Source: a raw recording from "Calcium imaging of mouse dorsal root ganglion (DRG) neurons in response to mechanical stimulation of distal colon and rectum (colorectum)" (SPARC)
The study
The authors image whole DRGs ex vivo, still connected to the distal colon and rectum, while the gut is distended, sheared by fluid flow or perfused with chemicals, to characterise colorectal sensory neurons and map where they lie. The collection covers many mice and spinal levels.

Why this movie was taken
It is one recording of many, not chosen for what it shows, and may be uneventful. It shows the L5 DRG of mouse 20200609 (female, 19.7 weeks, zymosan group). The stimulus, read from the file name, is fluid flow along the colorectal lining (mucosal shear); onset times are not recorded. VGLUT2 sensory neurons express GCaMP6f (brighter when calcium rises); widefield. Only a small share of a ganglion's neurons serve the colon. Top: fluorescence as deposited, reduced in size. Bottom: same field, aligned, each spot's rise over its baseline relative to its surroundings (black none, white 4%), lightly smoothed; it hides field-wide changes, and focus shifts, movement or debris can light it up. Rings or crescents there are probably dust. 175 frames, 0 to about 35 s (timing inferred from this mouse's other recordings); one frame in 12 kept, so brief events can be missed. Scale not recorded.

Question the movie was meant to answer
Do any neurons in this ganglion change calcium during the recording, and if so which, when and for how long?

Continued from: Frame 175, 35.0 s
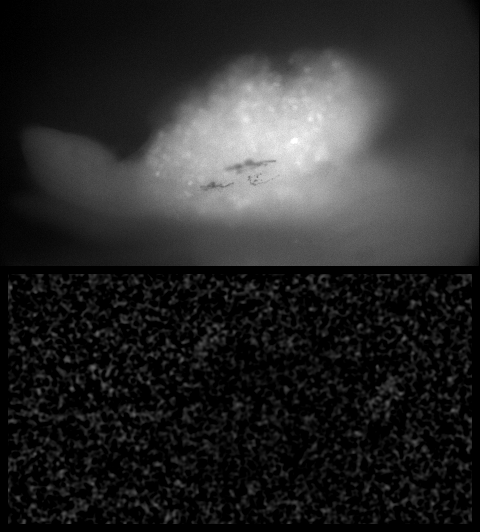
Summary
Colonic sensory neurons have their somata in ganglia such as L5. When shear excites their endings in the gut wall, spikes travel inward, and those invading the soma admit calcium, which GCaMP6f reports. Over 35 s the visible L5 neurons stayed near rest. Many somata kept a steady glow, including one very bright cell near the middle, and none of more than 100 resolved somata rose by even 1% over its surroundings.

What changed was the position of the tissue. The ganglion crept slowly at first, jumped at 7.8 s, jittered until 31.6 s and then settled. In the cleft beside the paler lobe of nerve or root tissue, bright spots (18.1 and 25.1 s, for example) alternated with dark patches under curved rims (16.5, 18.7, 21.1, 26.1 and 29.6 s), and a dark patch persisted once the movement stopped. Local deficits and shared timing fit small movements, perhaps against dust shadows, better than axonal calcium.

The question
No neuron shows a convincing calcium change, so I can name no responder, onset or duration. This is fairly strong evidence against sustained firing in clearly visible somata: in an L6 ganglion of another mouse under shear, the same measurement finds compact spots rising about 2.5 to 4% and lasting two seconds or more, and 2% rises of that length added to these somata would have stood out. The faint patch at 32.6 s is probably the rim of a dust shadow, since a ring lies at the same place in another recording of this ganglion.

Single spikes, brief events between kept frames, deep cells and steady firing absorbed into the baseline could be missed. The silence is what earlier work predicts: only seven of 791 colorectal afferents lay in L5, all high-threshold stretch-sensitive cells [PMC6513768]. One ganglion in one mouse cannot show that L5 is insensitive to shear.

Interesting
1. The jitter from 7.8 to 31.6 s may mark when flow was on. This mouse's other L5 shear recording moves from about 5.4 s and settles at the same 31.6 s, and its distension recordings also start moving near 5 s; an L5 ganglion from another mouse under shear stays still. My confidence is moderate that the stimulus drives the movement and low for the exact times. A logged pump signal, gut video and recordings with flow off or contraction blocked would test this.

2. One soma stays far brighter than its neighbours throughout. It may express more GCaMP6f, hold high resting calcium, be unhealthy or simply be better focused. The steadiness is clear, its cause is not. A calcium-independent reference or calcium-insensitive-wavelength excitation, a viability dye and a final depolarisation with high potassium would separate these.

3. If flow ran for over 20 s, zymosan did not make any visible L5 neuron fire strongly to shear here. It could still have sensitised the rare stretch-sensitive cells, or neurons in L6. Retrograde labelling from the colon, and paired L5 and L6 recordings in saline and zymosan mice with timed shear and distension, would show whether silence here reflects absent colonic cells or unresponsive ones.

